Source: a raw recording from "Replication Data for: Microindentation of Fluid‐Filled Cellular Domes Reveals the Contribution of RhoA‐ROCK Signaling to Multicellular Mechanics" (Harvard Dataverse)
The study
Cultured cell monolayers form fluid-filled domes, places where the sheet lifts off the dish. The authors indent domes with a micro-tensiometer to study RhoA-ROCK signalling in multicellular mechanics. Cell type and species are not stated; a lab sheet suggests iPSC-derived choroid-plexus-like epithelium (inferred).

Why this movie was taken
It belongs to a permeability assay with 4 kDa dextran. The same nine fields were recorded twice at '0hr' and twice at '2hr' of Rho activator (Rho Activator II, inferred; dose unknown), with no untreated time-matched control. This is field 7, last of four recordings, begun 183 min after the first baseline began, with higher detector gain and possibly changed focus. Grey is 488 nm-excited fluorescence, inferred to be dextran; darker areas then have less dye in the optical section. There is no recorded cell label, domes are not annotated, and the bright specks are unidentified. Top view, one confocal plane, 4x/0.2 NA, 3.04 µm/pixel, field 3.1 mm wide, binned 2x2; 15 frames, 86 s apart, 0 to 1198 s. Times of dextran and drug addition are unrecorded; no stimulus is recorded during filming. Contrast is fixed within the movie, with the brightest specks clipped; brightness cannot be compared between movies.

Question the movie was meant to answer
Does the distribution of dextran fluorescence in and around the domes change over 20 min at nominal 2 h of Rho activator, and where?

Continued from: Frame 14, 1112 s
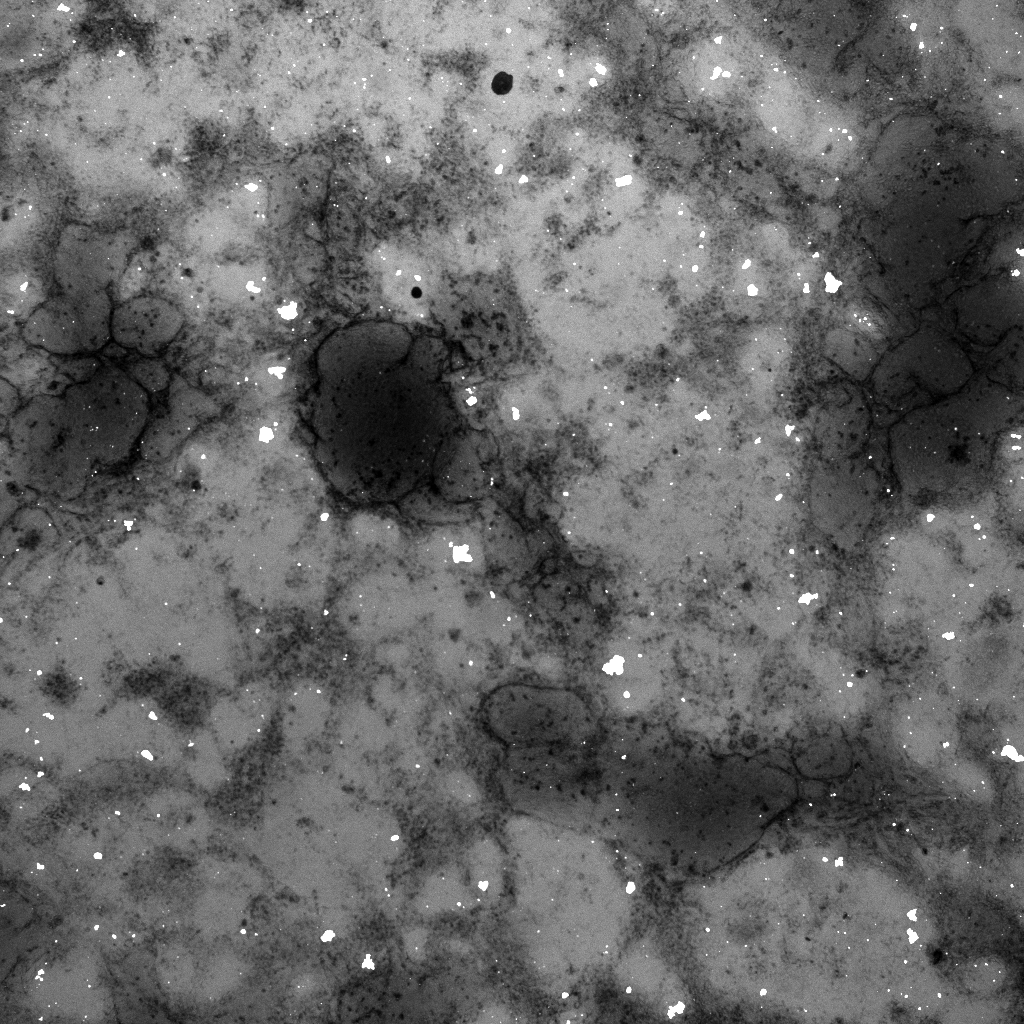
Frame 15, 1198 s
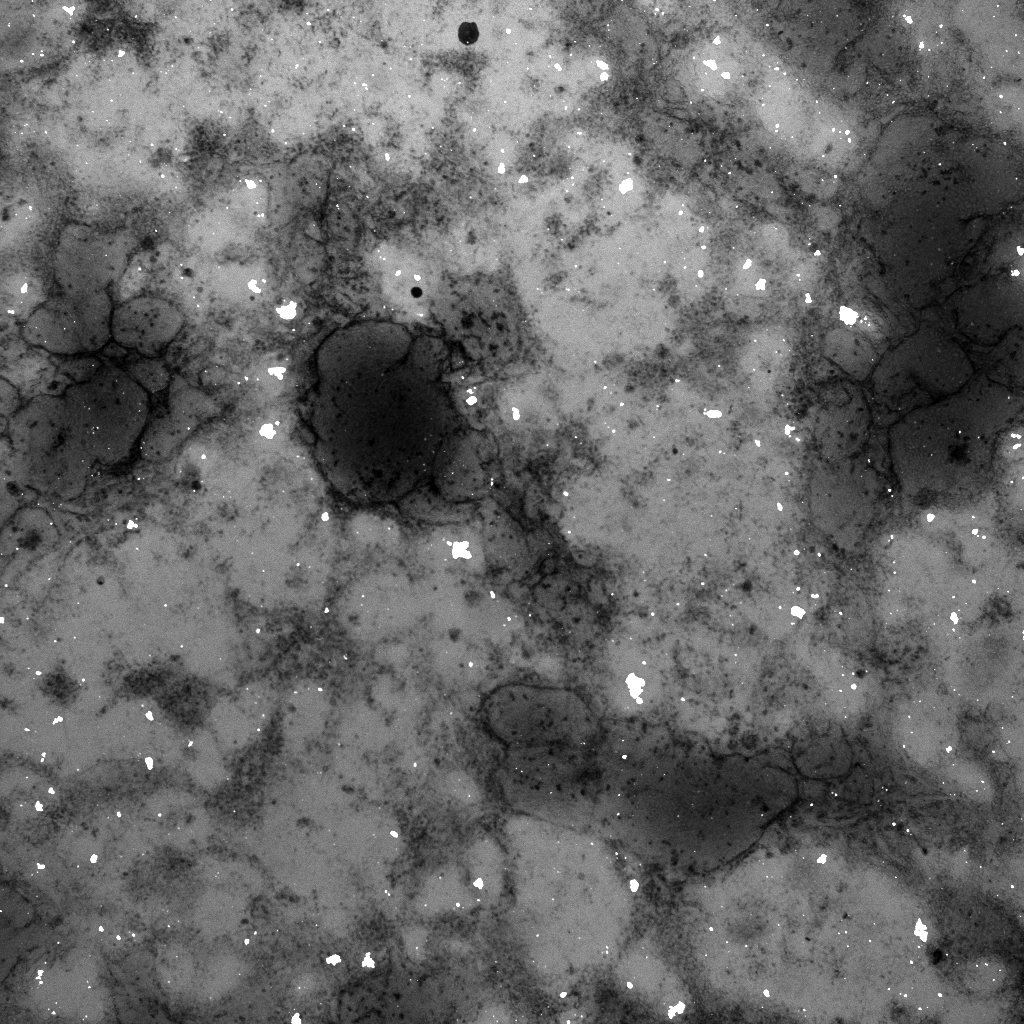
The epithelium ends the 20 minutes with its domes standing and dextran still lower within their outlines, but tracer signal has redistributed in one place. The main lower dome has risen from about 26% to 34% of the flat sheet's signal, and its neighbouring lobe from about 37% to 43%, while the sheet itself gained only about 4%. This fits dextran slowly crossing a sheet that still blocks fast leakage. A stretch of the lower dome's rim has also shifted inward by about 4 µm over the movie, so slight settling or loss of volume could contribute. The rounded dome keeps its rim, folds and dark core, and its small rise is not separable from field-wide brightening. None of this shows what the Rho activator did.

Loose material still moves over a nearly stationary sheet. The aggregate approaching the opposite lobed group travels another 110 µm and reaches small fixed specks at its folded margin, without deforming it. The large dye-excluding body moves about 180 µm, while the small one beside the rounded dome stays put. Two neighbouring aggregates near the lower edge of the field now appear as one, probably in loose contact. Uneven fluid flow remains the simplest explanation.

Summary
The epithelium, possibly choroid-plexus-like, rises into probable fluid-filled domes. In dome-forming epithelia generally, ion pumping draws water beneath the sheet, tight junctions limit its return, and myosin tension resists the pressure. Kidney cells pump this way, from apical to basal (PMC9050750); native choroid plexus instead carries its Na,K-ATPase on the apical side (PMC7915972), so how these cells inflate domes is open. RhoA-ROCK signalling can raise tension and may also strain junctions.

From 0 to 1198 s, the domes kept their rims, folds and partitions, without rupture, inflation or collapse. Within those fixed outlines, however, the main lower dome gained dye signal steadily, from about 26% to 34% of the flat sheet's level. The gain was near-linear and showed no front, as slow tracer entry through a restrictive sheet would produce.

Loose material, probably in the medium above the cells, also moved. An aggregate pair turned below the rounded dome through 513 s and had separated by 685 s; one member reached the lower dome group at 856 s and had left it by 1027 s. A dye-excluding body wandered and reversed. By 1198 s another aggregate had reached the opposite lobed group's margin. Uneven flow and weak adhesion explain this better than cell migration.

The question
Yes: dextran signal changes, slowly and unevenly. The main lower dome rises by about a third relative to the flat sheet, and its neighbouring lobe by nearly a fifth, while the sheet brightens by only about 4%. The upper part of one lobed side group rises slightly more than field-wide drift predicts. In the rounded dome and the other side group, the rise cannot be separated from that drift.

The movie answers this partly. A sudden, wide leak is unlikely, because free 4 kDa dextran would even out within minutes. Slow entry is the likeliest cause, but a stretch of the lower dome's rim also moved inward by about 4 µm, so settling that brings more medium into the single low-NA plane could contribute. The percentages are on the displayed scale and are not concentrations. The same dome was already brightening in the recording begun 23 min earlier. Domes in a neighbouring field gained 3–7% relative to their sheet over 9 min at baseline, and 16–23% over 20 min in the late run. Without a time-matched untreated control, the rise cannot be credited to the Rho activator.

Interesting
1. Neighbouring domes differ: the lower one fills in signal steadily while the rounded one barely changes. Their junctions may leak differently, or the lower dome may be shallower or settling. I am confident of the difference, less so of its cause. Confocal stacks over time with a membrane label would separate dome height from dye content.

2. The rounded dome's folded-off lobes carry more dextran signal than its core. They may be separate compartments with different leak, or simply lower parts of one dome. I am confident of the difference but unsure of its cause. Photobleaching one lobe would test whether lobes exchange dye.

3. Large aggregates move around the rounded dome, but none appears inside it. The dome wall may cross the focal plane and exclude them, supporting a closed, raised sheet. Confidence is low to moderate, since particles on top could be out of focus. Beads added above the cells and tracked through depth would test this.

4. Stationary, granular dark bands extend between domes, including from the rounded dome toward the lower group. They could be crowded cells, ridges or remnants of collapsed domes; their identity is a guess. Nuclear, ZO-1 and phospho-myosin staining, with earlier time-lapse of the same places, would distinguish these.

